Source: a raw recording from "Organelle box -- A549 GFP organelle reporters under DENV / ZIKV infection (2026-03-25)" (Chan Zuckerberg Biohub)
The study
Live A549 human lung adenocarcinoma cells, each well carrying one GFP-tagged marker (NPM1, H2BC21, ACTB, SLC3A2 or G3BP1), are imaged in 3D every 6 h on a spinning-disk confocal in two uninfected replicate wells, one Dengue-infected well and one Zika-infected well. The collection allows organelle markers and cell form to be compared with and without infection.

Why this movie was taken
It is one field of uninfected control well B4, one of 17 uninfected fields with this marker; it was not chosen for what it shows. Left panel: GFP-tagged SLC3A2, a plasma membrane marker, as a maximum projection that may not span the cells' whole depth, shown at gamma 0.7 with fixed contrast; the brightest parts can saturate. Right panel: label-free phase of the same field, one plane. Scale 0.353 µm per pixel, so each panel is about 211 µm wide. There are only 4 frames, at 0, 6, 12 and 18 h after the first; cells can move, divide or detach unseen between them. Bleaching, drift and focus are not corrected. Fields of one well may overlap and are not independent replicates.

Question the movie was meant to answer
Without virus, what do cell number, shape, arrangement and the SLC3A2 signal do over 18 h, as a baseline for the infected wells?

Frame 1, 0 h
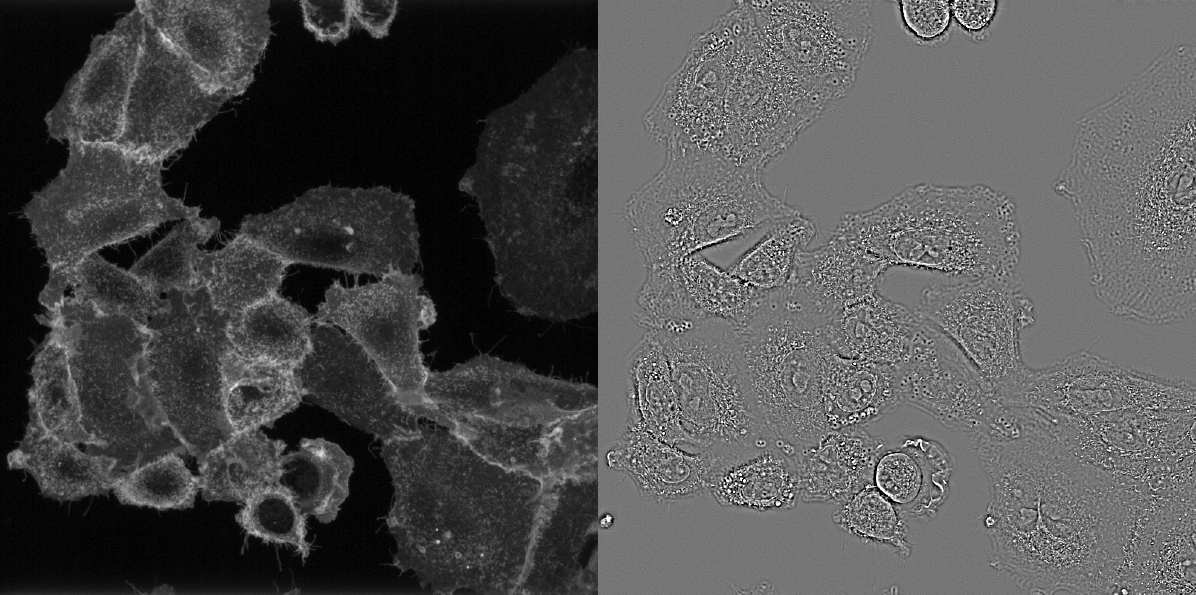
These A549 cells, derived from human alveolar epithelium, carry GFP on SLC3A2 (CD98 heavy chain). This single-pass glycoprotein is known to bring amino-acid transporters such as LAT1 and xCT to the plasma membrane and to bind β-integrins, linking nutrient uptake to adhesion and growth. The tag therefore outlines the cell surface, and these virus-free cells provide the baseline for judging infected ones.

The cells are subconfluent, forming a branching epithelial island with open substrate around it; cells cover about 64% of the field. SLC3A2 is at the surface as expected: it marks fine spikes along free edges (filopodia or retraction fibres) and dense short speckles over the cell tops, probably microvilli and small folds. It is brightest where neighbours meet, which may reflect two membranes standing on edge or overlapping as much as real enrichment. A few bright internal-looking spots could be endosomes.

The population is mixed. Broad, flat cells, including a very large, dim one standing apart, sit alongside compact, brighter cells; thickness and expression could both contribute. Phase shows nuclei and granular cytoplasm in most spread cells. Two rounded cells touching at the upper edge are probably recently divided daughters, though no division was seen. At the island's lower margin a round, refractile cell carries a ruffled lamella on one side and touches a compact neighbour; such ruffling suits spreading after division or fresh attachment better than entry into mitosis, though one frame cannot give its direction.

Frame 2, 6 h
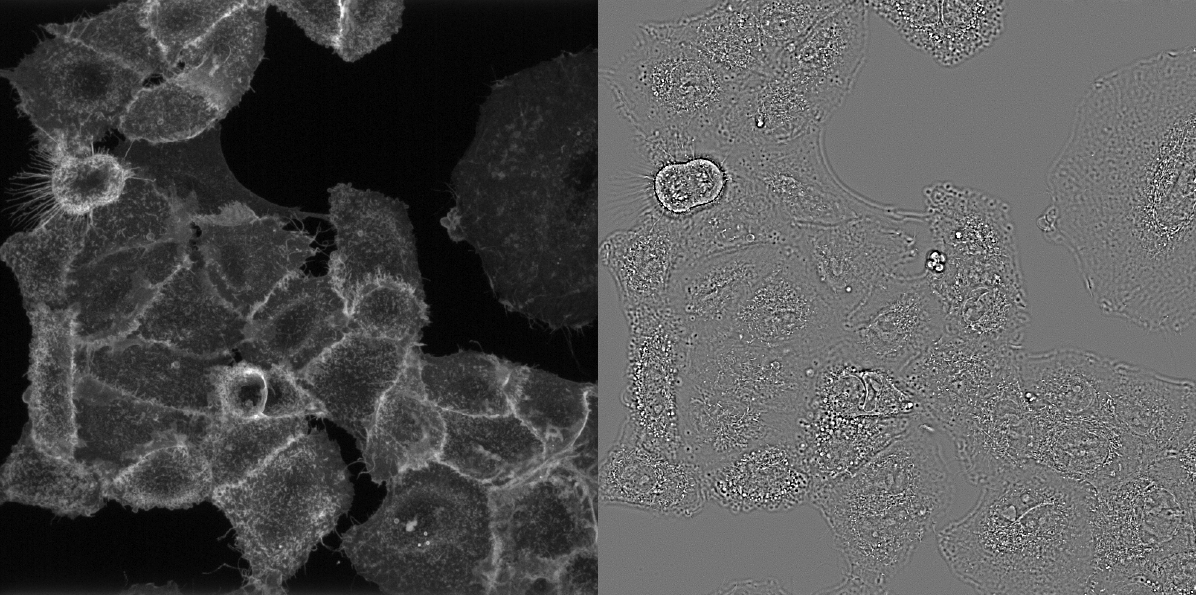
The island has become more cohesive and crowded over these 6 h, as expected of growing, motile epithelial cells without virus. Spreading cells have closed most of the internal gaps, cell cover has risen from about 64% to 75% of the field, and SLC3A2 now outlines more cells with longer, straighter shared borders. Division probably contributes, but cells also shift and cross the field edge, so the gain cannot be assigned to proliferation alone.

One cell at the upper-left margin is dividing: it has rounded, its waist is slightly pinched with two masses inside in phase, suggesting anaphase or early cytokinesis. SLC3A2-coated retraction fibres still tether it to its former footprint. The touching round pair at the upper edge has flattened into two cells sharing a bright border, supporting the daughter-cell reading. The ruffled round cell at the lower margin is no longer round, and a broad, spread cell fills its place.

A dim cell stretches along the upper gap with a smooth concave edge, probably under contractile tension between anchored ends. A bright SLC3A2 ring within the island is on one side a curved border between two cells: phase shows a nucleus on each side of it. One compact cell lay there at 0 h, so they could be daughters, with the more domed one bulging against the other. The large isolated cell stays spread and dim.

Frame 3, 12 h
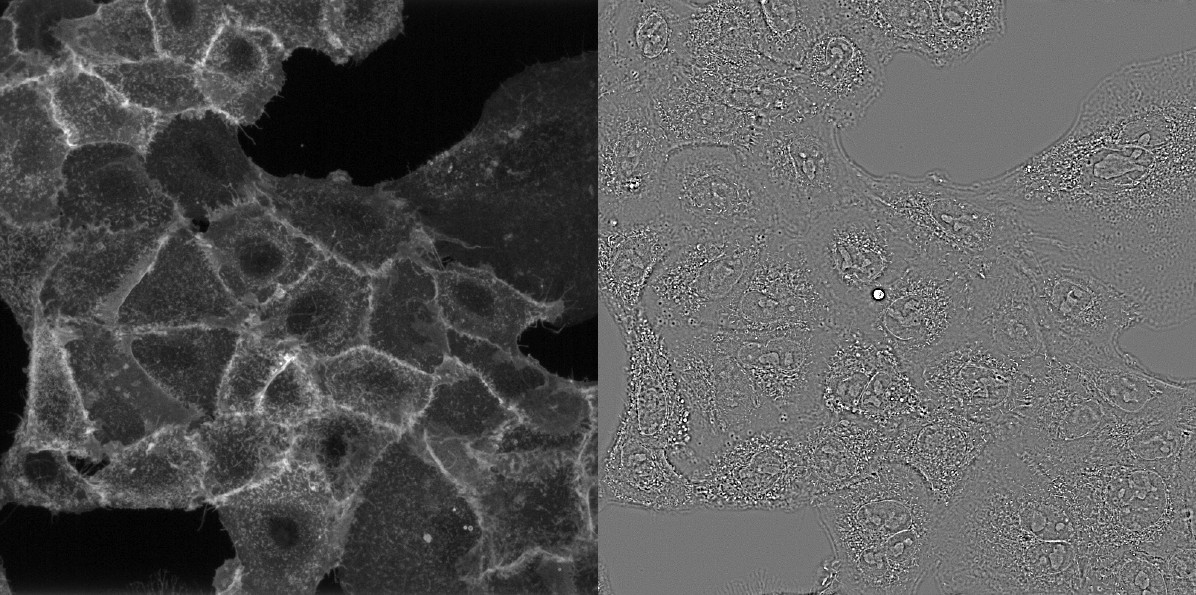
The virus-free cells are closing into a near-continuous sheet, now covering about 84% of the field. Neighbours have sealed the cleft in the lower island and filled the upper-left margin, and the formerly isolated giant cell now reaches the island through a broad, dim lamella. Both sides moved to make that contact: the giant cell's nucleus has shifted roughly 20 µm toward the island, and island cells now fill ground that lay open between them. More cells have become polygonal, with SLC3A2 outlining straighter shared borders, as expected when spreading cells meet, adhere and pull on one another. Some borders are wide bands or spiky fringes, suggesting overlapping lamellae rather than sharply sealed junctions.

The mitotic cell no longer stands out as rounded; it has probably divided and respread, but its daughters cannot be identified among the flat cells there. A dim cell in the place of the stretched one, probably the same cell, is more compact, and the remaining gap is still bounded by a smooth concave edge. The curved border of the former ring has straightened into a bright wall between two nucleated cells, as expected when two neighbours flatten against each other.

Several cells show dark centres over their nuclei, as rounded cells did at 0 h. Their nuclear regions probably rise beyond the projected depth; SLC3A2 loss is less likely. Two broad cells near the lower edge each hold what look like two or more nuclei within one SLC3A2 outline, so probable multinucleate cells occur without virus.

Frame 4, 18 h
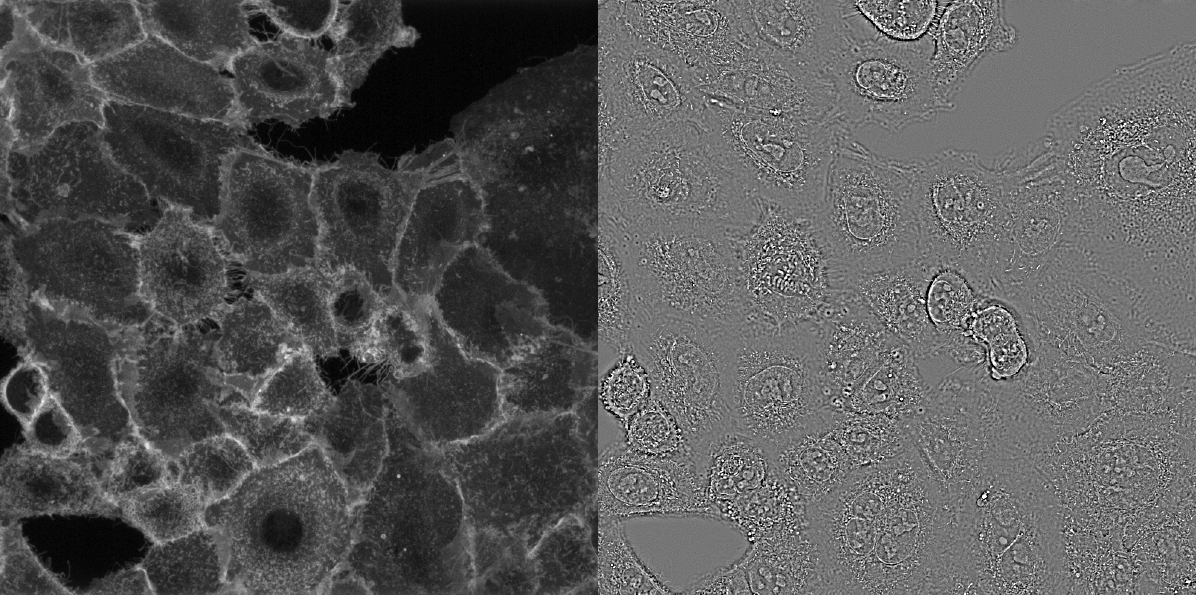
The uninfected sheet keeps filling in, now covering about 92% of the field, but rounding cells reopen small gaps inside it. A compact cell in the sheet has pulled back from its neighbours, leaving SLC3A2-coated strands across the clefts. These look like retraction fibres and persistent contacts, and the cell may be rounding before mitosis, though contraction alone could do this. At the upper edge, where two flat cells lay at 12 h, a large cell about 28 µm wide has become round and refractile with strands to its neighbours, a stronger candidate for mitotic entry.

Probable daughters appear along the lower-left margin, where small touching pairs occupy places held by single larger cells at 12 h, including a rounded pair at the left edge. Right of centre, a notched, two-lobed body could be in cytokinesis, but loosening or dying cells are not excluded; the round cell touching it keeps a visible nucleus and nucleoli, so it is not in mid-mitosis. Rounded cells show SLC3A2 as hollow rings, supporting the view that dark centres mark tops beyond the projected depth.

Cells have nearly enclosed the lower-left gap, shrinking its visible area from about 1,900 to 630 µm²; its smooth concave rim suggests edge tension. The upper gap has narrowed. The giant cell remains spread and dim, now broadly joined to the sheet.

The baseline is therefore crowding with ongoing rounding and probable division, while SLC3A2 stays at the surface; rounding or small gaps alone would not indicate infection.

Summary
SLC3A2 is known to carry amino-acid transporters to the plasma membrane and to bind integrins (PMC10562705), so its tag outlines how these A549 cells spread, touch and round up. At 0 h the cells form a branching, subconfluent island with spiky free edges. By 6 h they have closed most internal gaps, and one cell is rounded and pinched in probable anaphase or early cytokinesis, still tethered by SLC3A2-coated retraction fibres. The touching round pair from 0 h has flattened, as expected of daughters. By 12 h the cells are a near-continuous sheet of polygonal neighbours, and the giant cell has moved toward it and joined it through a broad lamella. By 18 h the sheet is more crowded. The upper gap has narrowed and a lower gap is nearly enclosed, small touching pairs stand where single cells lay, a large cell at the upper edge has rounded, and compact or rounded cells open small clefts spanned by strands. Spreading, adhesion, movement and probable division drive this together, but their shares cannot be separated at 6 h intervals.

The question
This movie answers it partly. By eye, cell number rises from about 28 at 0 h to 36, 38 and 42 at 6, 12 and 18 h, including partial cells and counting a probable multinucleate cell as one; division and migration into the field both could contribute. Cell cover rises from 64% to 75%, 84% and 92% of the field. Cells change from a loose island (0 h) to a cohesive, mostly polygonal sheet (12 h), with some rounding and small gaps at 18 h. SLC3A2 stays mainly at the surface in all four frames. Its brightest signal lies at shared borders already at 0 h, free edges are dimmer, and the network of shared borders extends as contacts grow. Mean signal over the covered area, corrected for the display gamma, rises about 13% by 12 h and then holds, so no overall loss is seen. Crowding and cell thickness could cause the rise, and uncorrected bleaching and limited projection depth leave the true amount per cell unknown; saturation is negligible. Two fields of the other uninfected well also fill in, by 24 to 28 points of cover, with mean signal up about 4% and 17%. One Dengue and one Zika field fill in too, so cover alone may not separate infected cells; so few fields cannot define variation or test infection.

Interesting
1. The giant cell stays dim throughout. Its nucleus is about 30 µm across at 18 h, against roughly 20 µm in its neighbours, and holds a large, irregular body, probably a merged nucleolus. It could be polyploid or senescent, with SLC3A2 spread thinly or expressed weakly; flat, polyploid giant A549 cells are known after staurosporine (PMC6199859), a drug not reported here. Size and dimness are clear; the cause is a guess. DNA content, senescence markers and SLC3A2 integrated over full depth would test this.

2. Smooth, concave edges span the upper gap at 6 and 12 h and the lower gap at 18 h. They suggest contractile actin arcs between anchored ends, with moderate confidence; in other epithelia concave edges move by purse-string-like contraction and convex ones by crawling (PMC12527913). Actin and phospho-myosin imaging, laser cutting or myosin inhibition would test this; frequent imaging would show how the lower gap closes.

3. Neighbours differ markedly in SLC3A2 brightness, notably a dim stretched cell at 6 h. This could reflect clonal expression, cell-cycle state or membrane spreading; confidence in a true expression difference is low. Lineage tracking at 10-minute intervals, a uniform membrane dye and surface antibody staining would separate these.

